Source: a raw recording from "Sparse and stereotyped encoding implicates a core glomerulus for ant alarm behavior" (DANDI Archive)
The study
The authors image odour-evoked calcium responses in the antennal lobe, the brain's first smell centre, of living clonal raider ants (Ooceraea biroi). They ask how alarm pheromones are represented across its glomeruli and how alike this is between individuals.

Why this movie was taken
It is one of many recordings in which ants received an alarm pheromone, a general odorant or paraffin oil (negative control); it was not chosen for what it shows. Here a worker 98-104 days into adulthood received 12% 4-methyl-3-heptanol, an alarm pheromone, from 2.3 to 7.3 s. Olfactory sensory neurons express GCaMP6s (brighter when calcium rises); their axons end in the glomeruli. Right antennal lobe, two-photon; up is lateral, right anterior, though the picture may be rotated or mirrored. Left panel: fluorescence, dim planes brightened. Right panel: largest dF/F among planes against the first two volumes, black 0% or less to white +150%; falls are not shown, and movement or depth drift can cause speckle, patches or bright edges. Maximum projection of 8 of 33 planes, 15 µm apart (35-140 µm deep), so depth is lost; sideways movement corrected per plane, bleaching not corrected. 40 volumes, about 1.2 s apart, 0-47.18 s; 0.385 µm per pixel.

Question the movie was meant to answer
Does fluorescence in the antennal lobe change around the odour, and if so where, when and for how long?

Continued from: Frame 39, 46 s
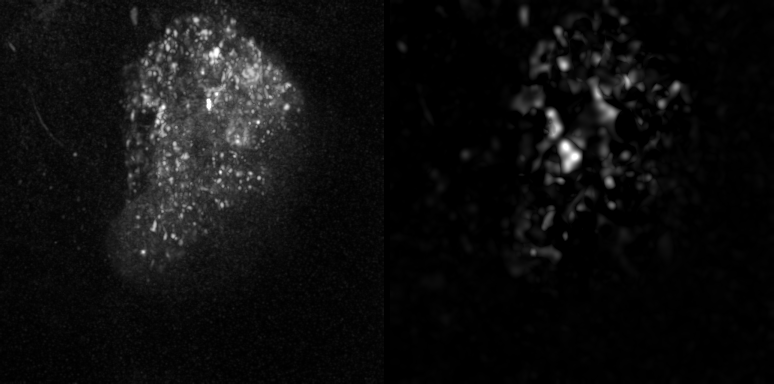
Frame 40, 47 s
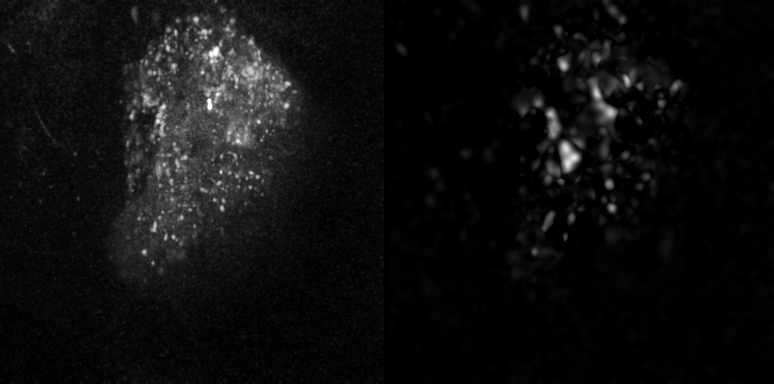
The brain has probably stayed near its displaced depth with a slight further shift, and the sensory terminals show no new calcium event in this last volume, about 40 s after the alarm pheromone ended. The posterior-central wedge dimmed only a little and kept its outline, and the central band held its shape. Slow GCaMP6s decay could produce such mild dimming, but so could a small change in misalignment.

Movement is better supported elsewhere: the posterior dark gap widened again, the fibre beyond the posterior side faded, and patches at the posterior-lateral margin and medial end weakened as a faint one appeared in the anterior-lateral lobe. Small spots near the anterior-medial edge persisted while the wedge stayed strong, so the see-saw is not strict.

The compact spot beside the ring is back near baseline, below 10%. Overall, no glomerulus rose convincingly during the pulse, and most changes accompany shifting anatomy. The exception is this spot, with two others that kept its time course: it rose from about 8 s, peaked at 19 s and faded by the end, which is probably a delayed calcium response, though one moving recording cannot tie it to the odour with certainty.

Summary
Olfactory sensory neurons carry odour signals from the antenna to glomeruli in the antennal lobe, where calcium entering their terminals should brighten GCaMP6s. At 0 s the terminals outlined the lobe and the dF/F map was almost empty, as its baseline definition favours. Faint patches appeared at 2.4 s, just inside the pulse, spread briefly over the lobe at about 4 s and almost vanished at 6 s with odour still present. No glomerulus built up a steady rise by 8 s. A compact spot just medial to the anterior ring then climbed from about 15% at 8 s to nearly 50% at 11 s and 120% at 19 s, and faded slowly to below 10% by 47 s. A central-lateral and a posterior spot followed a similar course. Most other changes were movement: patches filled the lobe most at about 17 s, then largely collapsed at 18 s when the anatomy realigned, leaving the compact spots. From about 21 s a posterior-central pinwheel and a central band dominated. They dimmed at 24, 30, 35-36, 39 and 44 s and returned in similar shapes between, remaining strong at 47 s. Most swings coincided with altered anatomy, so the brain was probably rocking through the imaging planes, although landmarks paired less well after 39 s.

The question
The movie answers the question only partly. During the pulse I saw no convincing sustained rise; the volumes from 2 to 8 s show weak, intermittent patches, and the anterior-lateral crescent predates the odour. The best candidate response is delayed: the spot beside the ring, with the central-lateral and posterior spots as weaker candidates, rising about 1 to 4 s after the odour ended, peaking 10 to 12 s after it and lasting roughly 20 to 30 s. These spots kept their places, ignored most swings of the pinwheel, and were strong at 18 s, when the tissue matched its baseline well. The ring-side place also brightened when this ant received the same odour or 4-methyl-3-heptanone in other recordings, and a spot in a similar anterior place in another worker rose from about 8 s. A sparse response would fit published work, in which alarm pheromones drive only a few of some 500 glomeruli (PMC11265976). I still cannot prove it: no paraffin oil trial was compared, the 19 s peak came with a depth shift, and slow drift could mimic the fade. The brightest late patches, the pinwheel and band, are probably displacement. Brief responses, suppression, or input in the unshown planes remain possible.

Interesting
1. The spot beside the ring answered late here, but within the pulse in another recording of this ant with the same odour. Slow odour arrival, varying receptor adaptation, release from inhibition, or different depths seen in projection could explain this. I am unsure. Measuring odour at the antenna and tracking that glomerulus in three dimensions over repeated odour and paraffin oil trials would test it.

2. The brain appears to rock repeatedly, with swings several seconds apart late on. Muscle contraction, gut movement or haemolymph pumping could drive it, and sampling every 1.2 s could disguise a faster rhythm. I am fairly confident of movement but not of its cause. Filming the body while imaging one plane quickly, with paraffin oil trials, would test this and any link to alarm.

3. Resting label forms a bright ring near the anterior side. It could be terminals crowding the rim of one glomerulus, or axons passing around it. I am unsure, because its outline changes with depth. Unprojected stacks with synaptic and glial staining would distinguish these.

4. Bright puncta dominate the resting lobe, and some change little in brightness. They could be axonal swellings, sensor aggregates or age-related autofluorescent granules. This is a guess. Imaging unlabelled ants of matched age, young GCaMP ants, and puncta under strong odour would separate these possibilities.

